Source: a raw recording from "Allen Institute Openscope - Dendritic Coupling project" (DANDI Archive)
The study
Awake head-fixed mice, free to run on a wheel, watch Gabor-patch sequences or natural movies that became familiar during habituation and are violated in later sessions. A dual-beam two-photon mesoscope records two depths of a visual cortical area at once, to ask whether coupling between apical dendrites and cell bodies depends on how well visual input matches predictions.

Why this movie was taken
It is one of many recordings in the collection, not chosen for its content, and may be uneventful. Male mouse 634402 (Cux2-CreERT2;Camk2a-tTA;Ai93, 141 days) has GCaMP6f in layer 2/3 pyramidal neurons of primary visual cortex; brightening reports calcium rises. Left: nominal 45 µm, aimed at apical dendrites, possibly with upper somata. Right: nominal 171 µm, aimed at cell bodies. Bright cells may ghost at the same spot in the other panel. Gabor sequences ('rotate' block) run throughout: four 0.3 s images, then 0.3 s blank, every 1.5 s. Surprise sequences: 7.9-12.1 and 30.4-34.6 s. Recorded running speed is 0 cm/s throughout. The 50.17 s excerpt has 160 frames, each averaging three raw frames (9.5 Hz), about 0.32 s apart. Motion-corrected and denoised by the authors; contrast fixed separately per panel; scale not recorded; view may be rotated or mirrored.

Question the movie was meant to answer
Does activity in either plane, or the relation between planes, differ between regular and pattern-violating sequences?

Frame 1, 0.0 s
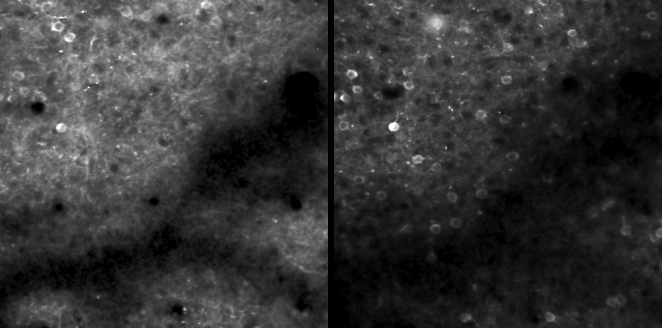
Layer 2/3 pyramidal neurons of primary visual cortex are being sampled at two depths. Their cell bodies combine visual drive arriving mainly on basal and proximal dendrites with feedback and modulatory input onto apical tufts near the pia. Spikes and dendritic depolarisation admit calcium, which GCaMP6f reports with a decay of a few hundred milliseconds, so responses to successive 0.3 s images will partly merge. The experiment asks whether violating a familiar Gabor sequence changes activity in the tufts, the somata or their relation.

In the shallow plane, a dense felt of neuropil holds thin dendrite segments and bright puncta, plus a few ring-shaped somata that are probably upper layer 2 cells. The deeper plane holds many more somata, ringed because GCaMP stays in the cytoplasm and leaves the nucleus dark. One deep cell is bright throughout, from high calcium or from indicator filling its nucleus; its counterpart at the same shallow spot is probably a ghost. Vessels cut round holes in the tissue, and the broad dark band in both planes is probably the shadow of surface vessels, so weak signal there need not mean silence.

The mouse is stationary and regular sequences are running. This single frame gives a baseline that mixes expression with activity.

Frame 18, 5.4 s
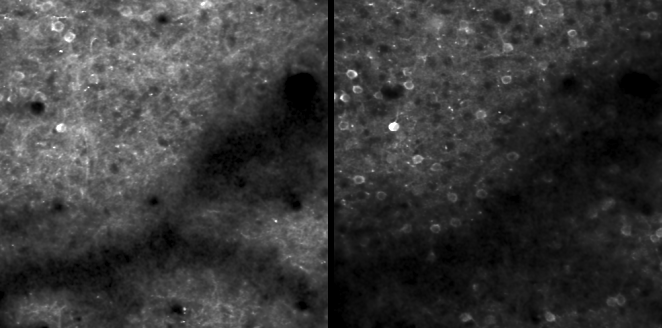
Layer 2/3 is firing sparsely under regular sequences. One deep pyramidal cell, a dim ring through 3.5 s, flares abruptly at 3.8 s, peaks at 4.4 s and is fading from 4.7 s, though at 5.4 s it is still above its starting level. That course fits a burst of spikes lasting about half a second, followed by calcium clearance. A faint ring appears at the same spot in the shallow plane only around the peak, so it is probably a ghost, not a dendrite firing with its soma. A second, blurred deep cell brightens briefly at 3.8 s.

Another blurred cell, probably just outside the deep focal plane, instead dims smoothly from the start, losing half of its excess signal in about 2 s. That is slower than GCaMP6f decay after a single spike, so its firing may be tapering after a strong bout, or its calcium or indicator may clear unusually slowly; a slight depth shift could contribute.

The shallow neuropil shows only small fluctuations, with scattered puncta changing, so no broad tuft event is evident. The isolated flare, seen once across several sequences and before any surprise, could be visual or spontaneous.

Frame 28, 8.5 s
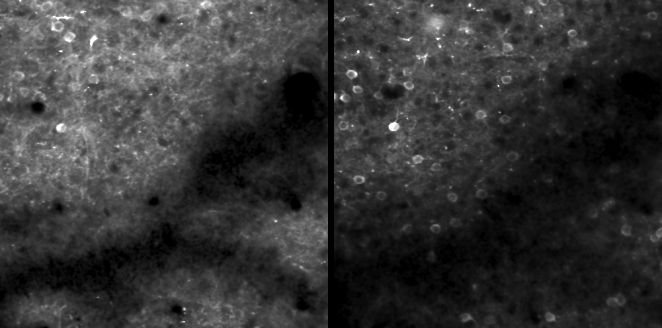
One layer 2/3 pyramidal neuron has probably fired a strong burst that spread through much of its arbor. At 6.3 s its branches are inconspicuous; by 6.9 s a spray of deep dendrites flares around the blurred soma, probably the one that had been dimming, which also brightens. Shallow segments almost directly above flare in the same frame. Some may be ghosts of the deep branches, but differently shaped ones suggest its own apical dendrites. Back-propagating spikes would explain this, perhaps aided by dendritic calcium spikes; frames this slow cannot show which compartment led.

The branches fade by 7.9 s, as thin processes clear calcium quickly, then partly rebrighten at 8.5 s with the soma. The first burst precedes the surprise onset at 7.9 s, so the violation cannot have caused it; the smaller second rise could be coincidence.

Separately, shallow segments beyond the vessel shadow flare at 6.3 s without an evident deep partner, perhaps because their soma is shaded or out of plane.

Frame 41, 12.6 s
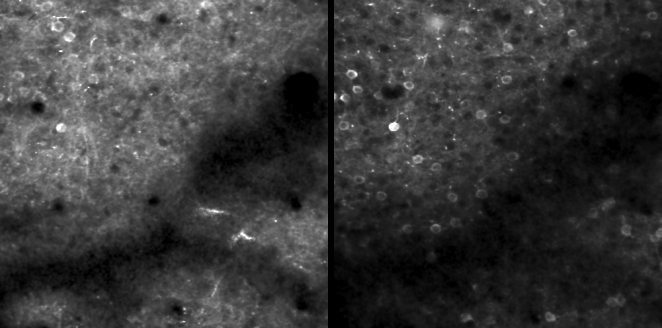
Through the surprise sequences, layer 2/3 keeps firing in brief, isolated events rather than as a population. The arbor that flared at 6.9 s dims by 9.2 s, then lights up strongly again at 10.7 s in both planes and has largely faded by 11.4 s. The same branch set returning points to repeated bursts by one neuron. It also did this before the violation, so the surprise is not needed to explain it.

Two deep cells flare singly: a ringed soma at 9.5 to 9.8 s, and an irregular profile beside the persistently bright cell at 11.4 s, probably a grazed soma or proximal dendrite. The ringed soma that burst at 4.4 s is active again, peaking at 8.8 and 10.4 s.

At 12.3 to 12.6 s, just after surprise offset, three shallow segments beyond the vessel shadow flare together. These are the segments that lit at 6.3 to 6.6 s, so their repeated joint firing makes it likely that they are branches of one apical arbor, and the earlier flare again rules out a need for surprise. No deep partner appears directly below, but shading could hide it, so this cannot be called a tuft-only event. The surrounding neuropil changes little.

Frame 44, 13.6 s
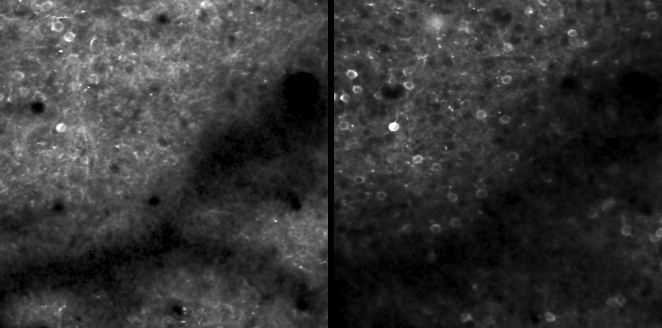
The apical branches that flared at 12.6 s are clearing their calcium together while the neuron with the widespread arbor fires again. The two brightest apical segments lose much of their signal by 12.9 s, are faint traces by 13.3 s and are almost back to their starting level at 13.6 s. The third, weaker one is already hard to see at 12.9 s. Their shared rise and fall, now seen twice, strengthens the idea that they are parts of one arbor, though synchronous input to separate cells would look similar. Pumps probably empty such thin processes quickly, and the steady fall without a second rise fits one brief burst or dendritic spike, with indicator decay setting much of the apparent duration.

No deep soma visibly follows this time course, so whether their cell body fired remains open. In the deep plane, the small branched profile of the widespread arbor brightens from 12.6 s, peaks at 12.9 s with other branches of that arbor and fades by 13.6 s. This is about as strong as its later bursts, while the curved and beaded shallow processes that flared with it at 10.7 s barely rise. It comes one frame after the distant apical branches, as it did at 6.6 to 6.9 s, so a shared visual drive is possible. The burst falls in a regular sequence, half a second after its onset.

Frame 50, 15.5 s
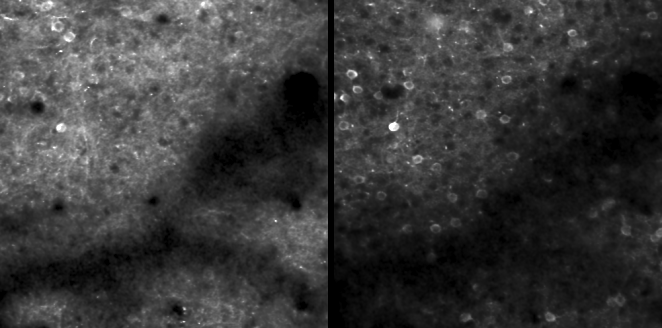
The deep layer 2/3 neuron with the widespread arbor has probably fired another burst, about two seconds after the surprise ended and soon after the one at 12.9 s. Its dendrites around the blurred soma begin to light up at 14.2 s, and more branches join at 14.5 s as the soma steps up in brightness. Most of the branch signal is gone by 14.8 s, consistent with back-propagating spikes briefly admitting calcium that thin processes then clear. The soma fades far more slowly and is still raised at 15.5 s.

A few shallow spots above also brighten at 14.5 s; they could be its apical branches or ghosts. The curved and beaded shallow processes that rose strongly at 10.7 s barely change, so the spread of calcium into the apical dendrites may differ from burst to burst. In slices, back-propagating spikes fail to evoke calcium entry in some layer 2/3 branches (PMC8979587). Similar flares before, during and after the violation argue against a response specific to surprise, although its strength could still vary.

By 15.5 s a shallow segment at the edge of the field brightens separately. Most shallow neuropil changes little, so activity remains sparse.

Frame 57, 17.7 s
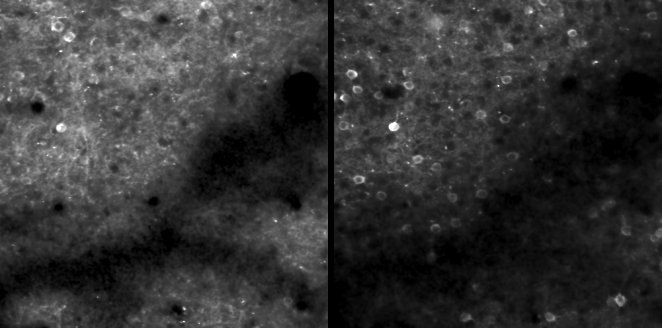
Layer 2/3 pyramidal cells keep taking turns firing under regular sequences. At 15.8 s the irregular deep profile beside the persistently bright cell flares, falling by half by 16.1 s. A short bright shape at the matching shallow spot is probably its ghost. The shallow segment at the edge of the field, rising at 15.5 s, peaks with it at 15.8 s; it is far from the ghost spot, so it may be a separate dendrite driven by the same image. The profile's earlier flare, at 11.4 s, also came about half a second into a sequence, which could hint at visual drive, though two events cannot show it.

The ringed deep soma that burst at 4.4 s brightens at 16.4 s, weakens by 17.0 s and rises again at 17.4 s, so it probably fired two bouts before its calcium cleared. Another flares at 16.7 to 17.0 s, and a third, beyond the vessel shadow, at 17.7 s; faint shallow rings directly above both are probably ghosts.

One shallow dendrite group brightens at 16.1 s and more strongly at 17.4 s, with no deep signal directly below. A deep segment nearby lights up at 17.4 s, possibly part of the same arbor. The surrounding neuropil brightens slightly in both planes early in the sequence at 15.8 s and settles again.

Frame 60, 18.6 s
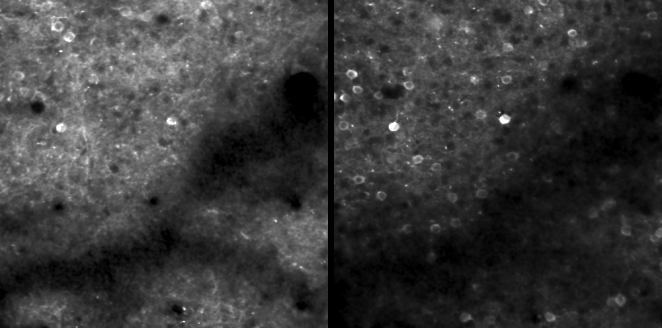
The deep ringed pyramidal cell that flared at 9.5 to 9.8 s has probably fired another strong burst. Its dim ring is unchanged at 18.0 s, flares at 18.3 s and is brighter still at 18.6 s, with much of the dark nuclear centre masked. The continued rise suggests spikes kept admitting calcium faster than it was cleared. A crescent at the matching shallow spot grows in step, so it is probably a ghost, not tuft activity. The rise begins around the blank and the next sequence's onset, as it did before 9.5 s, so the timing may repeat, but frames this slow cannot link it to a particular image. Because the earlier flare came among surprise sequences and this one among regular ones, neither needs the violation.

Meanwhile, the deep cell beyond the vessel shadow peaks at 18.0 s and largely fades by 18.6 s; its shallow ring is clearest at that peak, supporting the ghost reading. The soma with two bouts also dims. The shallow dendrite group and nearby deep segment are much weaker by 18.0 s, fading together as one arbor might. At 18.6 s, a small deep profile and faint shallow branches beyond the shadow brighten separately, while most neuropil stays near its level between sequences.

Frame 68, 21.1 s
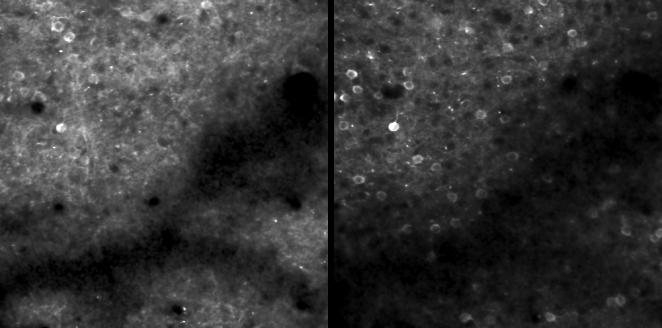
Layer 2/3 shows its broadest joint activity so far, early in the regular sequence that began at 19.9 s. At 20.2 s the neuropil in both planes reaches its highest level yet, while several cells peak with it, so many neurons probably received a common visual input. Before that, the strongly bursting deep cell clears its calcium: it weakens at 18.9 s, is a modest ring by 19.6 s and is nearly lost at 21.1 s. Its shallow counterpart fades with it, again fitting a ghost.

A deep cell in the vessel shadow flares at 19.6 s, showing that shading hides weak signals, not all firing. The ringed soma of the 4.4 s burst peaks at 19.6 s and again, more strongly, at 20.2 to 20.5 s. The blurred deep cell that brightened at 3.8 s flares sharply at 20.2 s, 0.3 s after sequence onset. Faint shallow spots above both are probably ghosts.

A triangular shallow profile against the large vessel rises through 19.9 s, peaks at 20.2 s and fades by 20.8 s. With no deep match, it is probably a genuine shallow event, perhaps in an upper soma or thick dendrite moulded to the vessel; slight vessel movement could contribute. The coincidence near 20.2 s fits visual drive, though one coincidence cannot establish it.

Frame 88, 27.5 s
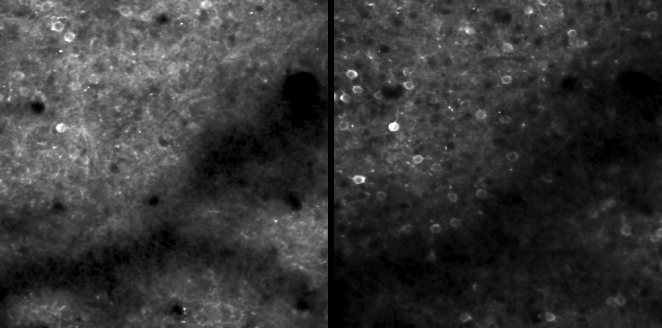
Layer 2/3 stays sparsely active under regular sequences, with two familiar deep neurons standing out. The irregular profile beside the persistently bright cell flares at 23.3 s and is gone by 24.3 s, having been inconspicuous at 22.1 s. Its strong flares so far, at 11.4, 15.8 and 23.3 s, all fall about 0.4 to 0.5 s after a sequence began, which strengthens the hint of visual drive by an early image. It stays dark in most sequences, so any such response is unreliable.

The ringed soma of the 4.4 s burst, quiet through 25.9 s, brightens at 26.2 s, peaks at 26.8 s and is still strong at 27.5 s. Because GCaMP6f decays within hundreds of milliseconds, this suggests continued or renewed spiking, not one brief event. No clear shallow dendrite follows it.

The persistently bright cell has barely changed, so indicator-filled nucleus is likelier than sustained firing, although its centre is too bright for small changes to show. The neuropil looks nearly steady by eye, but it is faintly brighter in the first half of a sequence than in the later images and blank in at least 15 of the 18 sequences so far. Such shared, reliable neuropil responses are known in mouse V1 (PMC5519560), and here they suggest that the sequences weakly drive many processes at once.

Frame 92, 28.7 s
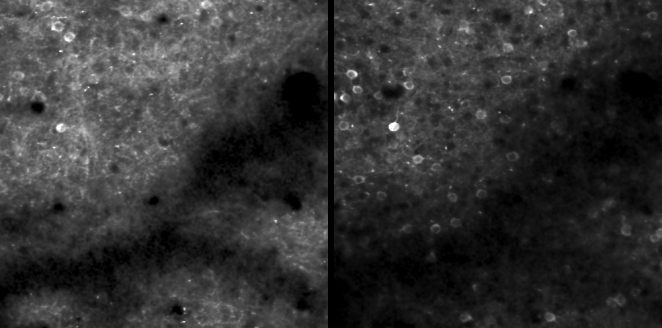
The ringed deep neuron has probably stopped its burst, and its calcium is now being cleared. Strong at 27.5 s, the ring is weaker at 27.8 s, much reduced by 28.1 s and a faint outline by 28.4 s. A fall over roughly half a second fits GCaMP6f decay without many new spikes, and supports the earlier view that renewed or continued firing kept it bright. It fades while a fresh regular sequence is being shown, so those images did not sustain its response.

The blurred deep cell that flared at 20.2 s peaks again at 27.8 s and fades by 28.4 s, so the two cells do not fall in step. Its peak comes 0.4 s after sequence onset, close to its earlier ones at 3.8 and 20.2 s, which makes an early-image response likely for this cell too. The short, thin process rising from the persistently bright cell has been visible since the start, so it is probably that cell's resting dendrite filled with indicator, not a new event.

The shallow upper somata stay steady, with no matching tuft event, leaving a sparse baseline before the next surprise.

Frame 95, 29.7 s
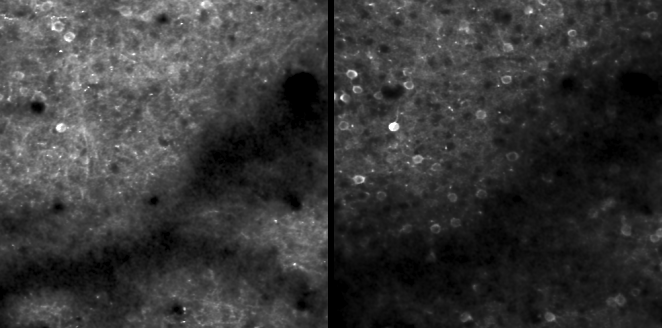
Layer 2/3 is again firing one or two cells at a time, during the last regular sequence before the surprise. The irregular profile just beside the persistently bright deep cell flares at 29.3 s, weaker than before, and has mostly faded by 29.7 s. It again comes about 0.4 s after a sequence began, which further favours an unreliable visual response to an early image over spontaneous firing. The shallow segment at the edge of the field, which flared with it at 15.8 s, does so again at 29.3 s. The two lie far apart, so they may be different cells driven by the same image, although branches of one neuron cannot be ruled out.

The ringed deep soma that cleared its calcium at 28.4 s brightens at 29.3 s and more at 29.7 s, so spikes are probably still adding calcium faster than it is cleared. No shallow dendrite clearly follows it.

The thin process on the bright cell is unchanged, as expected of a resting dendrite. Beyond the vessel shadow, a short shallow segment lights up only at 29.7 s, without an evident deep partner. The remaining shallow neuropil changes little, so nothing here suggests a tuft-wide change ahead of the violation.

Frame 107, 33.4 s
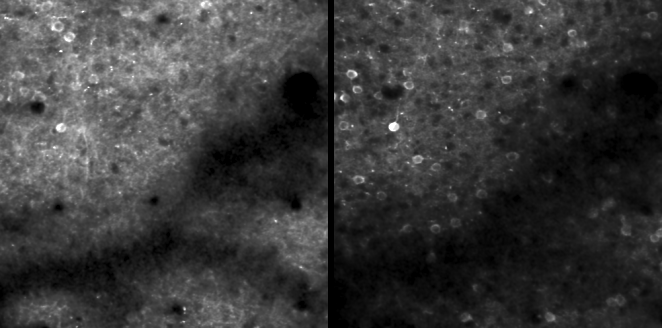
Layer 2/3 enters the second surprise block still firing cell by cell, with no population-wide change. The irregular profile beside the persistently bright deep cell flares strongly at 30.6 to 30.9 s and is nearly gone by 31.6 s, again peaking about half a second after a sequence began. It does not flare in the second surprise sequence, from 31.9 s. Keeping its timing in both regular and surprise sequences favours a response to an early image over one to the violation. The shallow segment at the edge of the field rises with it at 30.9 s.

The ringed soma that was filling with calcium at 29.7 s peaks at 30.0 s and clears by 30.9 s, then flares again at 32.5 to 33.1 s and is weaker by 33.4 s. It probably fired a second burst, but the one before the surprise means novelty need not be the cause. Both bursts peak during the later images of a sequence. A deep cell beyond the vessel shadow also brightens around 31.6 s.

In the shallow plane, a beaded process beside the bright cell's ghost starts to brighten at 30.0 s, before surprise onset, peaks at 30.3 s and fades by 30.9 s, probably a local dendritic event. The surrounding neuropil shows no evident tuft-wide response.

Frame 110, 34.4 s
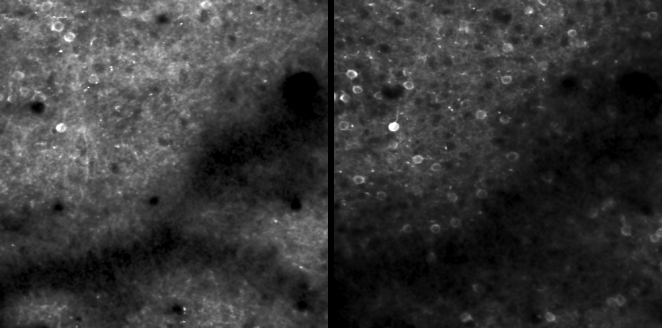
The layer 2/3 neuron behind the irregular deep profile beside the persistently bright cell has probably fired another short burst, in the last surprise sequence. The profile is inconspicuous at 33.4 s, flares at 33.8 s, weakens by 34.1 s and is a faint trace at 34.4 s, a rapid calcium rise followed by a fall at GCaMP6f's pace. It again peaks about 0.4 s after sequence onset, which strengthens the case for an early-image response that continues through the surprise block. Its unchanged timing gives no sign that the violation is needed. This flare is among its strongest, but only slightly larger than the one at 11.4 s.

A patch at the matching shallow spot brightens only at 33.8 s. It is probably a ghost, so it does not show apical dendrites firing with the soma. The shallow segment at the edge of the field flares in the same frame; it lies too far away to be a ghost of the profile, so it is probably another process with similar visual tuning, or a distant branch of the same cell.

A dim ringed soma elsewhere in the deep plane brightens modestly by 34.1 s. The rest of the shallow neuropil changes little, so no tuft-wide response appears as the block ends.

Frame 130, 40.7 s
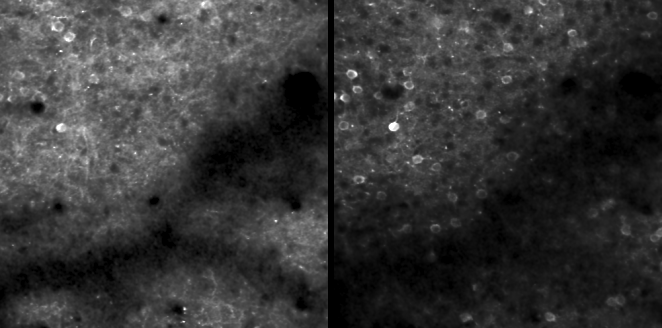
Layer 2/3 stays sparsely active as regular sequences resume, and the neuron with the widespread arbor fires again after about 20 quiet seconds. Its branched deep profile and other branches flare at 36.0 to 36.3 s, with the curved and beaded shallow processes rising in step, and again at 38.5 s; both sets have faded by 39.8 s. The first burst comes late in a regular sequence, more than a second after surprise offset. The blurred soma steps up at each.

The irregular profile beside the persistently bright cell starts to rise at 36.6 s and peaks at 36.9 s, 0.5 s into the sequence, so it keeps its usual timing. The blurred deep cell seen at 27.8 s brightens at 35.3 and 39.8 s, each about 0.4 s after a sequence began, further favouring an early-image response. The ringed soma of the 30.0 and 33.1 s bursts flares at 35.0 to 35.3 s and at 40.4 s. The persistently bright cell itself brightens slightly at 35.7 to 36.0 s, so it is not wholly silent.

Three shallow branches near the large vessel peak at 36.9 s together with a deep segment nearby, as one of them did at 17.4 s, so they are probably parts of one arbor. Most neuropil shows no lasting aftereffect of surprise.

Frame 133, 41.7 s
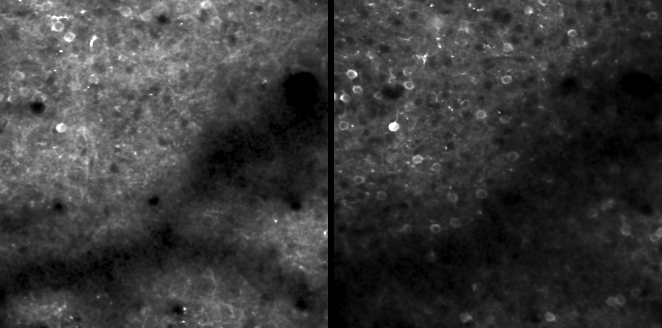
The deep neuron with the widespread arbor has probably burst again, sending calcium into dendrites at both depths. Its small branched profile and scattered deep segments are quiet at 41.0 s, flare together at 41.3 s and start weakening by 41.7 s, while the blurred soma steps up. A curved shallow process near the upper somata, and a beaded one above them, flare in the same frame and remain bright at 41.7 s. They differ in shape from the deep branches. Their brightness relative to the deep branches also varies several-fold between bursts, whereas a ghost should keep a nearly fixed ratio. Both points favour apical dendrites of the same cell, reached by back-propagating spikes, over ghosts alone.

A different ringed soma, on the opposite side of the persistently bright cell from the irregular profile, brightens by 40.7 s, peaks at 41.0 s and has faded by 41.7 s. It rises around the blank and the start of the 40.9 s sequence. The irregular profile itself stays dark in this sequence, so its early-image timing is not contradicted. The ringed soma active at 40.4 s also clears its calcium. Other neuropil changes little, so this is mainly one arbor's event, not a tuft-wide response.

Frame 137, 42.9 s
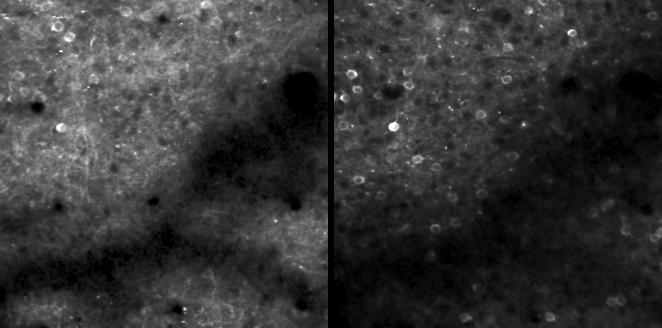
The widespread arbor is clearing the calcium from its 41.3 s burst, and the spiking has moved to other layer 2/3 cells. Its deep branches are nearly lost by 42.0 s. The curved shallow process falls sharply in the same step, then holds as a thin, steady trace through 42.9 s, probably resting indicator rather than continued input. The beaded process near the upper somata also fades. This near-shared decline in both planes fits one neuron's dendrites recovering together, though synchronous cells could look similar. The blurred soma barely fades over the same second, so it clears its signal far more slowly than the branches do.

A ringed deep soma, the one that flared at 17.0 s, is clearly brighter by 42.3 s, peaks at 42.6 s and has weakened by 42.9 s. Its faint shallow match, clearest at the peak, is probably a ghost. The rise starts around the blank and the next sequence's onset, as it did at 16.7 to 17.0 s, so this cell may respond at that transition, though frame averaging prevents linking it to an image. A small punctum, probably a dendrite, brightens only by 42.9 s, while most neuropil changes little.

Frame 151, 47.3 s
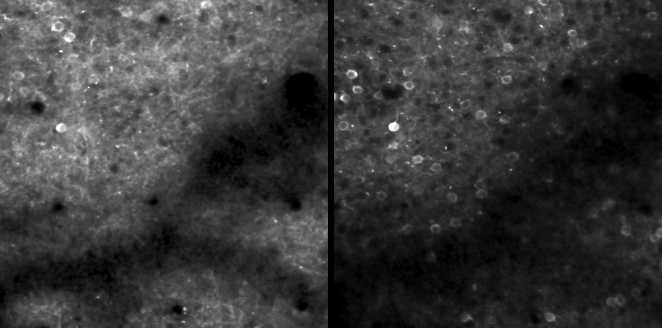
Layer 2/3 continues its sparse, repeating activity late in the regular sequences, as two familiar neurons probably burst one after the other. The small branched deep profile of the widespread arbor flares from 44.5 s and peaks at 44.8 s, and so do the curved shallow process and the beaded one near the upper somata. This further pairing across depths strengthens the view that they belong to one cell whose spikes reach its apical dendrites. The curved process stays bright at 45.1 s, when the deep branches have mostly faded, so further spikes or slower local clearance may sustain it; it is a thin trace again by 45.8 s. It is also unusually bright for the size of the deep flare, which suggests that apical spread is graded.

The irregular profile beside the persistently bright cell leads, already bright at 44.2 s and peaking at 44.5 s, with a probable shallow ghost, and is almost gone by 45.1 s. It brightens weakly at 47.3 s. These rises begin within about 0.4 s of sequence onset, fitting its usual early-image timing. The shallow segment at the edge of the field flares with it at 44.2 to 44.5 s.

The cells active at 42.9 s clear their calcium, and most neuropil changes little.

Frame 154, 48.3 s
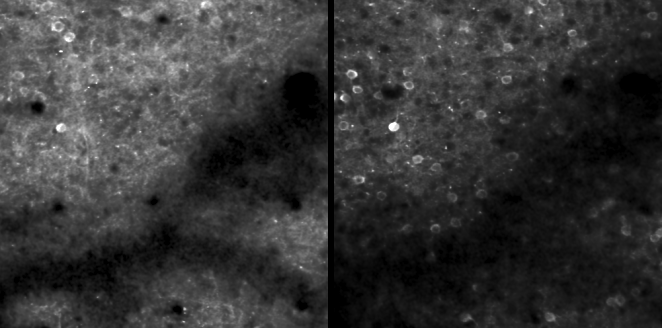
The ringed deep layer 2/3 neuron that has burst most often in this field has probably fired another short burst during a regular sequence. Its soma is a faint outline at 47.3 s, brighter by 47.6 s, and peaks at 48.0 s, when short stubs beside it, probably proximal dendrites, also light up. The two-step rise suggests that spikes kept adding calcium faster than it was cleared. By 48.3 s the ring has lost much of its signal but stays above its starting level, as expected if firing has stopped and GCaMP6f is decaying.

The rise spans the later images and the fall begins around the blank. Most of this cell's earlier peaks, such as those at 4.4, 10.4, 16.4, 26.8, 30.0, 33.1 and 40.4 s, also came about 0.9 to 1.2 s into a sequence, so a late image probably helps to drive it. Others came at different times, so part of its firing may be spontaneous.

The irregular profile beside the persistently bright cell has lost most of its 47.3 s flare by 47.6 s, consistent with a brief event early in the sequence. The shallow neuropil changes little, with no clear dendritic partner for the ringed cell.

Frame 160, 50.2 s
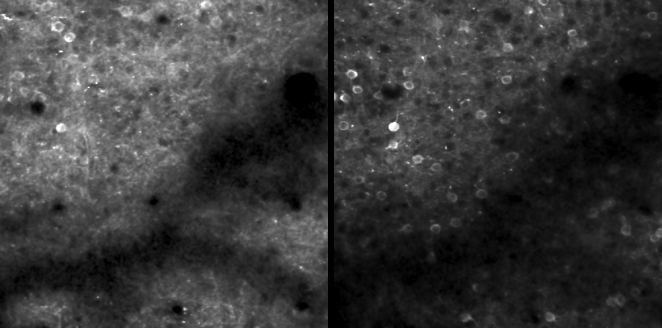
After about a second of near quiet, the irregular profile beside the persistently bright deep cell has probably burst again, early in a regular sequence. It flares only at 50.2 s, about 0.3 s after sequence onset, with a small brightening at the matching shallow spot that is probably a ghost. The shallow segment at the edge of the field flares with it, as in most of its earlier events. A small deep spot beside the widespread arbor's branched profile also lights up. The arbor's other deep branches and its curved and beaded shallow processes stay quiet, so this is probably a separate dendrite, as seen at 20.2 s, not another arbor burst. A short shallow process brightens earlier, by 49.9 s.

All the irregular profile's flares now peak 0.3 to 0.6 s into a sequence, which is very unlikely by chance, so visual drive by an early image is well supported. The arbor's bursts are less tightly timed.

The ringed soma active at 48.0 s has cleared most of its calcium by 48.6 s. Across the excerpt the neuropil in both planes rises by a few percent early in each sequence and falls in the later images and blank, to a similar extent in regular and surprise sequences. The visual drive is therefore shared but weak, and no clear effect of surprise appears.

